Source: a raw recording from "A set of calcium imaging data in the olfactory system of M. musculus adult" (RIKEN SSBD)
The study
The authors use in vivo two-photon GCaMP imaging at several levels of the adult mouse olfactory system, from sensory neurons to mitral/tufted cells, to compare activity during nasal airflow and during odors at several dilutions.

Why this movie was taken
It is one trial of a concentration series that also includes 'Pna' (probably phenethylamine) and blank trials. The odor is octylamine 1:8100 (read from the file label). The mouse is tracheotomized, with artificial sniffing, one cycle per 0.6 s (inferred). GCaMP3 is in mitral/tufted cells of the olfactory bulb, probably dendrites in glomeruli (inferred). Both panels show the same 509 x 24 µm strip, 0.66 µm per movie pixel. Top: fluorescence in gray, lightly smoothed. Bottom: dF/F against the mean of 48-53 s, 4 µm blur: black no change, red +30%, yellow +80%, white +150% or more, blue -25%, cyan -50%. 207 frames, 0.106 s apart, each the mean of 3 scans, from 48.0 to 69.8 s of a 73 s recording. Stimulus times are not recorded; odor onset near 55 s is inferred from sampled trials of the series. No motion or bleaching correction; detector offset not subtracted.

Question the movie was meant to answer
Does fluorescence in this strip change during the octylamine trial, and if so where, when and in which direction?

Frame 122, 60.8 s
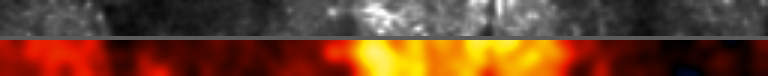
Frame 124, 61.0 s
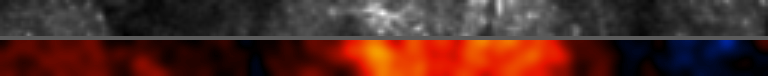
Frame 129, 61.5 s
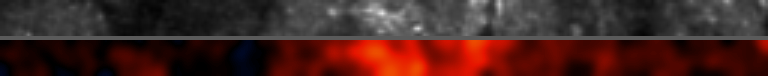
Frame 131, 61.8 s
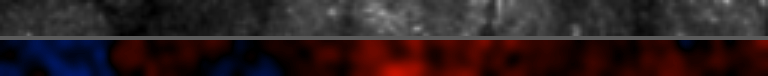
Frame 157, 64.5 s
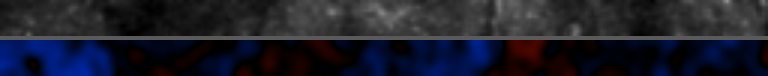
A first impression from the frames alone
A glomerulus nearly silent to airflow pulses with the sniffs after the odor while its neighbour loses its rhythm. Seen: the leading block rises above rest within its own borders at 62.9, 63.6 and 64.2 s, while the adjacent second block stays below rest. The notes give sniff-timed peaks near 62.5, 63.0, 63.7 and 64.3 s, up to about +13%, fading by 66 s. Before the odor it barely followed the sniffs, and it had faded fastest during the odor. Inference: residual odor in each inhalation may drive the most sensitive receptor type, but its earlier fading makes a revived response notable. Release from interglomerular inhibition as the second block goes quiet, or rebound after local inhibition, are alternatives. The result is a temporary exchange of sniff rhythm between neighbours.

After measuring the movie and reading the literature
One smell unit skips a sniff, then pulses
In both trials of one odor, a smell-processing unit in one mouse's brain that barely reacts to plain air stayed silent for one artificial sniff after the odor ended and then answered the next four or five sniffs with shrinking pulses, a sequence not seen in two trials of another odor or in one of plain air.

Not testable here: odor concentration, airflow and sensory input were not recorded, so the cause stays open. Evidence is two octylamine trials and three controls in one strip of one mouse.

Seen. The leading block hardly follows the artificial sniffs before the odor (2.1% at sniff frequency, against 8-10% in the left, second and right blocks). It responds first to octylamine and runs down most, to about a third of its early level in 2 of 2 trials, while the second block holds near 90%. After the last odor peak the next sniff is empty in 2 of 2 trials. An added 10% pulse would have been seen there; one of 5% might have been missed in 1:8100. Then come five clear pulses in 1:8100 and four in 1:2700, shrinking. They are confined to the block, and drift is at most 0.3 pixel. Averaging three scans per frame blurs latency but cannot make this rhythm in one block.

Controls. The gap-then-pulses sequence appears in 0 of 3: blank, Pna 1:2700, Pna 1:100. The controls are not fully quiet. Pna 1:100 leaves a fading tail in the same block without a gap, and the blank has isolated larger sniffs. So post-odor activity is not special to octylamine; the skipped sniff with revival is what was seen only there.

The first reader's 'exchange of rhythm' is not supported. The left block loses more rhythm than the second (10.5 to 0.4%), the right keeps it, and the second does not recover on the lead's schedule.

Inferred. Fading tails in the lead after Pna 1:100 and in the right block after octylamine 1:2700 suggest odor outlasting the stimulus. Pulses come later in the cycle than during odor, as weaker input should. A decaying residue alone fails, because its largest effect belongs in the sniff that is empty, and because the stronger odor gave fewer pulses. Residue plus recovery from adaptation is my choice at even odds. Against it, the left block stays silenced for about 3 s, so recovery cannot share one time course. Brief inhibition, a delivery transient or raised airflow sensitivity remain possible; the right block's response during the empty sniff speaks against cleared air.

Literature. The record does not mention this and the probable paper was not readable. The nearest paper opened, PMC13066794, establishes post-odor responses in mitral/tufted glomeruli; adaptation is known too (PMC8474650). What remains new is the skipped sniff followed by revival in a glomerulus that was strongly active during odor: a new case of a known kind.

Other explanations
1) Transient inhibition of the lead, from neighbours or its own periglomerular cells, then release; 20%. For: pulses start as the second block's signal reaches its floor, and input in the gap is below baseline in 1:2700 (-11.4). Against: release needs a drive, and plain air barely drives this block. Untested.
2) Odor-delivery transient that clears the port for one sniff; 15%. For: exactly one sniff in 2 of 2. Against: the right block responds in that same sniff (15.5 and 64.7), and Pna 1:100 shows no gap in the lead. Untestable without an odor trace.
3) Airflow sensitivity of these sensory neurons raised after odor; 10%. For: locked to airflow, latency near the airflow value. Against: airflow responses in left and second blocks fall at the same time. Untested.
4) Motion, bleaching, neuropil bleed-through or display; under 5%. Drift at most 0.3 px, block-confined, the dim gap does not pulse. Projection or averaging: each frame averages three scans over 0.106 s and is lightly smoothed, which blurs latencies and could hide a brief, small response in the gap, but cannot create a 0.6 s rhythm in one block. The dF/F baseline (48-53 s) sets the sign of the mean, not the pulses. The strip shows one plane and the excerpt stops at 69.8 s.

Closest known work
Nearest opened: PMC13066794 (passages). Mouse mitral/tufted glomeruli and locust neurons have OFF responses anticorrelated with ON responses. Same: activity after offset. Left as new here: the pulsing glomerulus was itself strongly ON, and the event is resolved sniff by sniff with one skipped sniff.
PMC8059884 (passages): inhalation-linked glutamate onto mitral/tufted dendrites facilitates, adapts or is suppressed over sniffs; some responses return slowly after offset. The passages read describe no gap followed by revived pulses.
PMC8474650 (passages): mitral/tufted cells adapt to repeated odor, and receptor neurons largely recover within 6 s. Supports an adaptation account; no post-odor pulses in the passages read.
PMC11908152 (passages): glomeruli whose response falls at higher concentration; no offset sequence in the passages read.
PMC7378796 (passages): sniff-locking of receptor and output neurons; background.
PMC6666444 (Lecoq 2009, peripheral adaptation) and PMC4299258 (Connelly 2015, mechanosensitivity): tried, not in the open collection.
Patterson et al. 2013 on odor afterimages: from memory; the search did not return it.

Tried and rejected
Sub-pixel drift, repeated-frame and saturation checks: no artefact. Off-frequency fits as noise control. Hidden response in the empty sniff, by adding known pulses: 10% would be seen, 5% would not be in 1:8100. Bleed-through: the dim gap does not pulse, and the lead's pulses correlate 0.42-0.47 with the second block; the 0.77 with the right block is expected from the shared sniff clock. 'Exchange of rhythm' between two blocks: rejected. A purely decaying residue: disfavoured. My earlier claim that the pulses are simply absent in all controls: narrowed, because Pna 1:100 leaves a tail.

